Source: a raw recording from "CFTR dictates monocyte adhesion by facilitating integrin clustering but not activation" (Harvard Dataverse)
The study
The authors ask how the chloride channel CFTR, mutated in cystic fibrosis, affects the way monocytes adhere, and which aspects of integrin behaviour are involved. One assay records monocytes in a flow chamber on three experiment days, with or without the chemokine CCL2 and with 0, 10 or 50 µM CFTR inhibitor.

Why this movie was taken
It is one of several short fields from the 2022-09-15 experiment without inhibitor and without CCL2 (the latter inferred from the folder label). 'Adherence' names the assay, not what each cell does. The cell source is not recorded for this assay; other parts of the study use human blood monocytes. The paper describes a chamber coated with P-selectin and ICAM-1. Images are transmitted light with DIC-like relief; nothing is fluorescently labelled, so integrins cannot be seen. Dark bands at top and bottom appear to be channel walls. Flow runs right to left (inferred). Single panel, 512 x 512 px, about 0.97 µm per pixel (inferred); 30 raw frames, 0.1 s apart (inferred), 0 to 2.9 s, without registration or shading correction. Shear stress and time since flow began are unknown; no addition during the movie is recorded.

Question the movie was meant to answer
How do monocytes behave on this coated surface under flow without chemokine or inhibitor, and do any stay in place over about 3 s?

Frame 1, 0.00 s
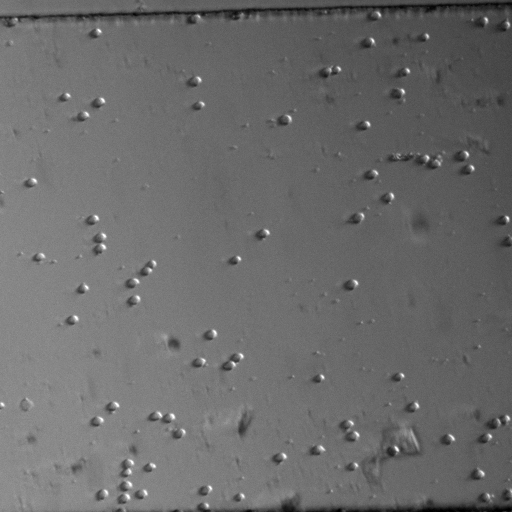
Monocytes are meeting an artificial version of an inflamed vessel wall: a chamber coated with P-selectin and ICAM-1, with flow probably running from right to left. In leukocytes generally, PSGL-1 on microvilli catches P-selectin through bonds that form and break fast enough to let a cell roll. β2 integrins such as LFA-1 then hold ICAM-1, weakly when bent and firmly once extended and in their high-affinity state. CCL2, acting through CCR2, normally drives that switch from inside the cell. Here both CCL2 and the CFTR inhibitor are absent, so the movie probes the baseline: whether selectin contact, perhaps with partly primed integrins, is enough to hold cells against drag.

Several dozen cells already lie in roughly one focal plane, presumably at the coated surface. They are round, about 11-12 µm across, which fits monocytes, and show no obvious spreading or leading edge, so they have not visibly begun to crawl. Most are single, but some touch in pairs or short rows; captured cells can recruit others, though chance contact would look the same. The much smaller particles could be platelets or debris. One frame cannot separate arrested cells from rolling or merely settled ones; displacement over the next 3 s will be the test.

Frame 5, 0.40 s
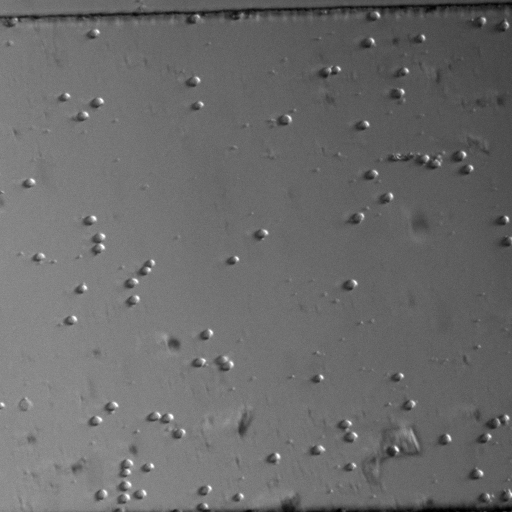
The monocytes now separate into held and slowly moving cells, which suggests that reversible bonds are braking many of them against the flow. Most creep downstream by only about 0.3-2.5 µm in 0.4 s, typically 1 µm (2-3 µm/s), and the fastest steady creeper reaches 6 µm. Others do not move and small surface particles stay fixed, ruling out stage drift. This supports right-to-left flow. The creeping fits selectin rolling, in which PSGL-1-P-selectin bonds break at the rear as new ones form ahead, although rotation cannot be seen here.

One touching pair below mid-channel shows what losing that grip may look like. Its upstream member advances about 1 µm or less per frame until 0.3 s, then moves about 12 µm past its partner within a single frame, over 100 µm/s, and looks softer in focus. It has probably lost its tethers and been carried over or around the partner. The partner shifts only about 1 µm in that frame, perhaps pushed, so its own bonds hold. That contrast implies strong adhesive braking elsewhere. The near-stationary cells could be integrin-arrested or simply pausing between selectin bond ruptures; 0.4 s is too short to tell.

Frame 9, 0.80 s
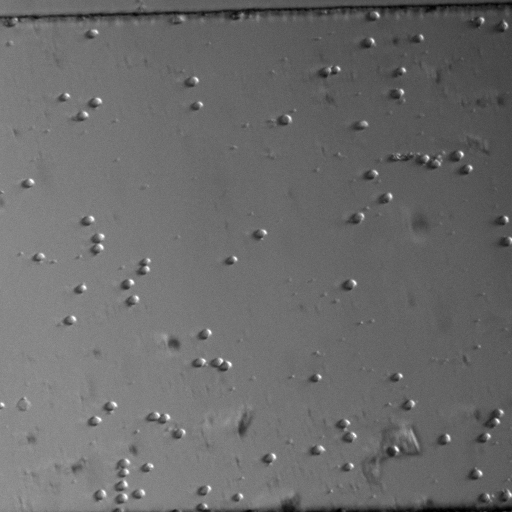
The monocytes keep rolling slowly or holding, and the cell that slipped past its partner has regained its grip. It returns to focus immediately downstream of the partner and slows to about 5 µm over 0.4 s, most of it early. That strengthens the reading that it was carried over a neighbour and then re-tethered, probably through fresh PSGL-1–P-selectin bonds, perhaps helped by contact with the partner.

A monocyte at the upper channel wall shows another sudden release: it barely moves until about 0.7 s, then travels roughly 13 µm in one frame and blurs. A brief hold therefore does not prove integrin arrest. Near the upstream edge, another cell moves around the side of its nearly stationary partner, so neighbours also act as obstacles that deflect cells.

Elsewhere rolling remains uneven, with faster cells covering about 4 µm while several others show no clear displacement. Those are candidates for firm adhesion, without added CCL2, but long selectin pauses remain possible.

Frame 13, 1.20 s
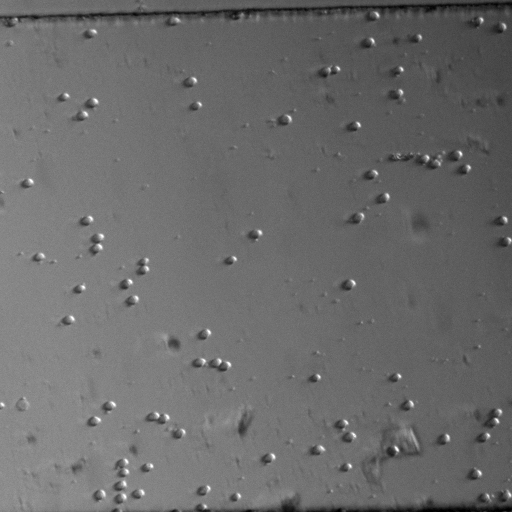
Monocytes are re-forming brakes after slipping, so losing grip on this surface is often temporary. The cell that broke loose at the upper wall is sharp again and travels only about 5 µm, mostly early on. Above mid-channel, another monocyte looks soft at 0.8 s, moves about 5 µm in the next 0.1 s (roughly 50 µm/s), then sharpens and slows to 5-10 µm/s. This is what renewed contact followed by fresh PSGL-1–P-selectin bonds would produce, although settling back into slower fluid near the wall could contribute.

A cell near mid-channel does the reverse: its steps lengthen from under 0.5 to about 2 µm per 0.1 s, probably as its bond number falls, without full release.

Several monocytes, including two beside a fixed string of small particles, show no clear displacement while others advance 2-4 µm. They remain arrest candidates without added CCL2, perhaps through already active integrins; debris or non-specific sticking could also hold some.

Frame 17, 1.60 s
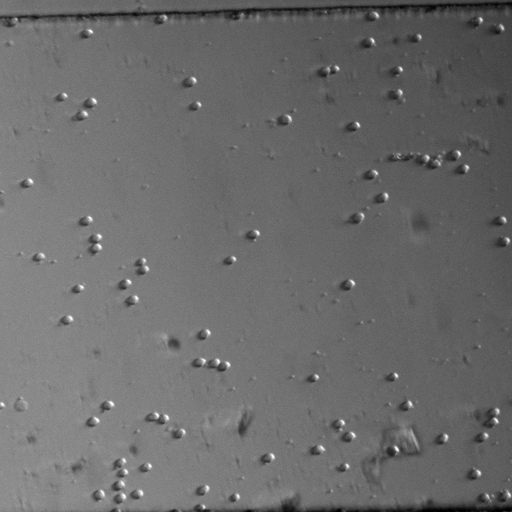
Each monocyte appears to set its own pace through its own bonds. Several touching or nearly touching pairs, whose members should feel similar flow, move unequally: in the upstream half of the lower channel one cell gains about 3.5 µm while its partner gains under 1 µm, and pairs toward the downstream end split similarly, one creeping 2-3 µm while the other scarcely moves. Differences in bond number or integrin state could explain this, though shielding by a neighbour may contribute.

Slipping remains brief. The cell at the upper wall that broke loose earlier advances about 12 µm, of which about 10 µm falls between 1.2 and 1.4 s, then nearly stops, as expected if tethers fail and new ones catch. The speeding-up seen near mid-channel did not end in release; cells there now move about 2 µm or less.

The two monocytes beside the particle string, and several isolated cells, still hold. In a row of three below mid-channel, the trailing pair creeps only about 1 µm toward a stationary leader, so a held cell can gather others behind it without active recruitment.

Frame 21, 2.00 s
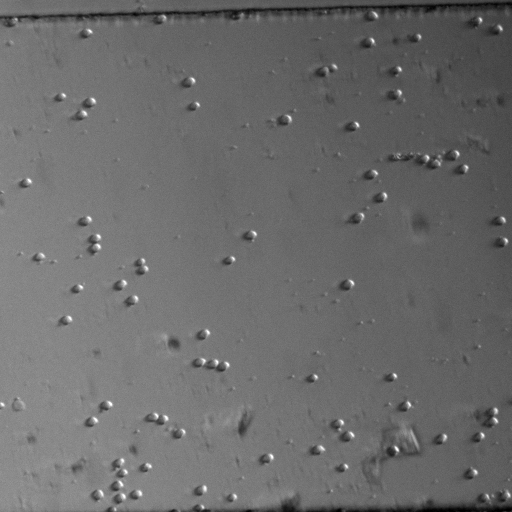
The monocytes keep their brakes on through this interval: none breaks fully free, and the clearest mover, a cell beside a touching pair on the downstream side, travels only about 5 µm. It moves little at first, steps about 2 µm between 1.8 and 1.9 s (roughly 20 µm/s), then slows. That stutter without loss of focus fits a few PSGL-1–P-selectin bonds failing while others still hold, a milder slip than the earlier jumps.

Most other movers advance only about 0.4-2 µm, typically 1 µm. The row of three tightens again as its middle cell creeps 1-2 µm toward the still leader. In a touching pair in the upper channel, the upstream monocyte shifts slightly sideways and looks softer at 2.0 s; it may be starting to lift past its partner.

The two cells beside the particle string, and several isolated ones, still show no clear displacement. Their longer hold strengthens the case for firm adhesion without added CCL2, but cannot distinguish integrin–ICAM-1 bonds from non-specific sticking.

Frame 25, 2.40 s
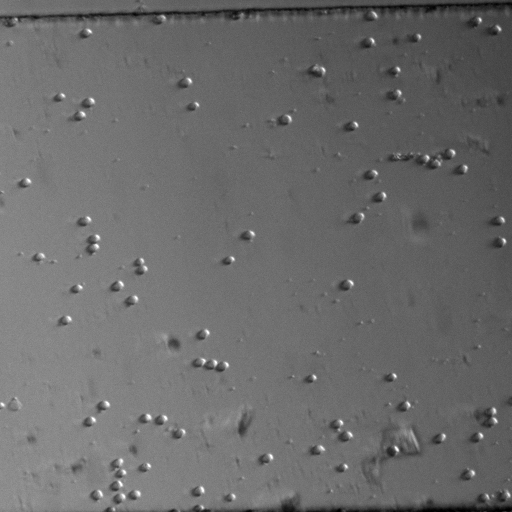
One monocyte now climbs over its neighbour and slows there, so a cell in flow can be braked by another cell as well as by the coating. The upstream member of the upper-channel pair, already softening at 2.0 s, loses its place and is carried about 15 µm by 2.2 s (roughly 80 µm/s). It then overlaps its partner, with its leading side already projecting downstream, and gains only 2-3 µm more by 2.4 s. The partner shifts about 3 µm, most of it as the climber arrives, as if pushed. Brief cell–cell bonds could slow the climber; in other leukocytes, L-selectin on one cell can bind PSGL-1 on another. Jamming against the partner, or fresh bonds to the coating on its far side, are also possible.

Neighbours can also part. In a touching pair in the lower channel, the leader pulls about 7 µm ahead while its partner moves about 1 µm, so any bond between them was weaker than the drag, or absent.

Other rollers mostly advance under 3 µm. One gains about 4 µm toward the two monocytes beside the particle string, which still hold, as do several isolated cells and the leader of the row of three.

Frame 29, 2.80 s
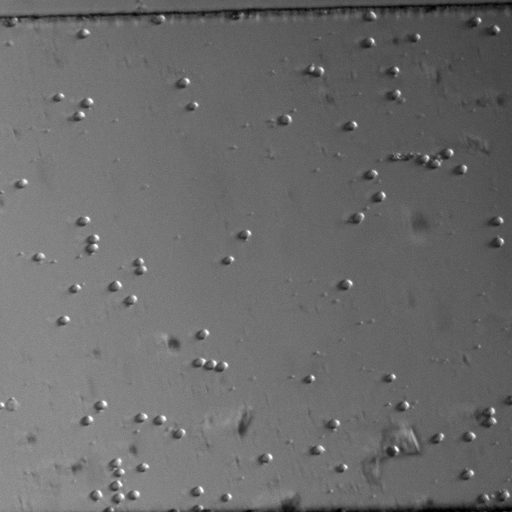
One monocyte now breaks away completely, showing that adhesion here can fail outright. In a lower-channel touching pair, the member nearer the wall leaves between 2.4 and 2.5 s. Its motion-blurred path appears as a faint streak about 70 µm long running downstream from its old place, continues as a second streak about 160 µm long at 2.6 s, and reaches the downstream edge by 2.7 s. It therefore travels at roughly 1.6 mm/s without re-tethering in view, about 500 times faster than a typical creeping cell, which shows how much braking the surface bonds provide. Probably its last bonds failed together; its partner creeps only 3-4 µm.

Farther upstream, another monocyte softens at 2.5 s, advances about 6 µm by 2.6 s, then sharpens and slows to a total of about 8 µm. Fresh PSGL-1–P-selectin bonds could have caught it.

The climbing monocyte keeps moving, gaining 4-5 µm while its partner gains 1-2 µm, so by 2.8 s it emerges on the partner's downstream side: the neighbour only delayed it.

The two monocytes beside the particle string, the row's leader and several isolated cells hold for nearly the whole movie without CCL2. This supports baseline firm adhesion, though integrin involvement remains unproven.

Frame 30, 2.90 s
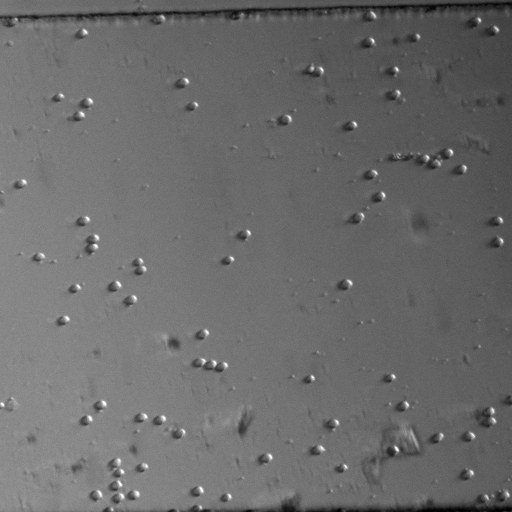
Over this last 0.1 s the monocytes hold or creep without any visible release, which is what brakes made of several bonds should allow over most short intervals. The clearest mover, a single cell near the upper wall on the downstream side, gains only about 1.7 µm (roughly 17 µm/s), and most other rollers gain well under 1 µm. The monocyte that climbed its neighbour and the partner behind it, still touching, both shift 0.5 µm or less, so after being delayed it seems to be braked again, by the coating or by its neighbour.

Eleven cells, including the two beside the particle string and the leader of the row of three, end the movie within 0.4 µm of where they began, whereas nearly every other cell has moved 3 µm or more. So without CCL2 or inhibitor, this surface supports two fairly distinct behaviours: slow movers that probably roll on PSGL-1–P-selectin bonds, sometimes slip and usually regain hold, and a subset held for about 3 s. Creeping cells rarely pause for more than 1 s, so long selectin pauses explain that subset less well than firm attachment. Integrins could provide it: in human neutrophils P-selectin alone can activate β2 integrins locally within a second (PMC9692129). Non-specific sticking could too, since several held cells sit beside particles; longer recording and integrin or ICAM-1 blockade would help separate them.

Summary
Monocytes on this P-selectin and ICAM-1 surface behave as if braked by bonds that form and break. In leukocytes generally, PSGL-1–P-selectin bonds support rolling, and active β2 integrins on ICAM-1 support arrest. Neither molecule is visible here.

From 0 to 2.9 s most cells stay round and creep downstream in uneven steps. Of about 75 cells, most cover about 5-14 µm, averaging 2-5 µm/s, while eleven move 0.4 µm or less and almost none fall in between.

The brakes sometimes fail. One cell passes its partner at over 100 µm/s between 0.3 and 0.4 s, then slows. A cell at the upper wall jumps about 13 µm near 0.7 s, slips again at 1.2-1.4 s and then nearly stops. Another climbs over its neighbour from 2.0-2.2 s and emerges downstream by 2.8 s. One lower-channel cell lets go between 2.4 and 2.5 s and is swept to the downstream edge by 2.7 s at about 1.6 mm/s, roughly 500 times the creeping speed. Most slips end in regained hold, probably through fresh bonds.

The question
Without CCL2 or inhibitor, the population is mixed: most monocytes creep, a few slip and usually regain hold, and some stay in place. Comparing 0.00, 0.80, 1.60, 2.40 and 2.90 s shows eleven cells with no clear displacement, including the two beside the particle string and the leader of the row of three. The frames at 0.3-0.4, 0.7-0.8, 2.0-2.2 and 2.4-2.7 s show the slips and the loss.

The movie answers the question partly. It clearly shows that cells hold for about 3 s, but not why. Creeping cells rarely pause beyond 1 s, so long selectin pauses are a weaker explanation; active integrins, including ones primed by P-selectin itself, and non-specific sticking on or beside debris all remain. One CCL2 field from the same day looks very different: several hundred cells, about 96% of them held over the same time. That fits CCL2 turning creeping into arrest, but two single fields with unknown shear and contact time cannot prove it.

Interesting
1. Several slips end after roughly one cell diameter (about 10-15 µm), whereas the lost cell travels over 300 µm without stopping. In rolling mouse neutrophils, membrane tethers about 10 µm long carry load and their breakage causes small forward jumps (PMC4928115). Tethers might limit or trigger these slips; re-landing or one-frame sampling could look similar. The slips are clear, the mechanism is a guess. Faster imaging with a membrane dye and PSGL-1 blockade would test it.

2. A pale, low-relief cell near the downstream edge travels about 14 µm, much like the ordinary creepers. If it is a damaged cell, creeping may need surface ligands more than living activity. Its movement is clear, its identity is not. A viability dye, and fixed cells on P-selectin or blank coating, would test this.

3. Touching neighbours rearrange: some cells pass over or around a slower partner, some pairs turn side-on to the flow, and others part. Collisions could therefore trigger release or delay cells, biasing adhesion counts. I am fairly sure of the rearrangement, less of the cause. Varying cell density and blocking L-selectin would separate obstruction from cell–cell bonds.

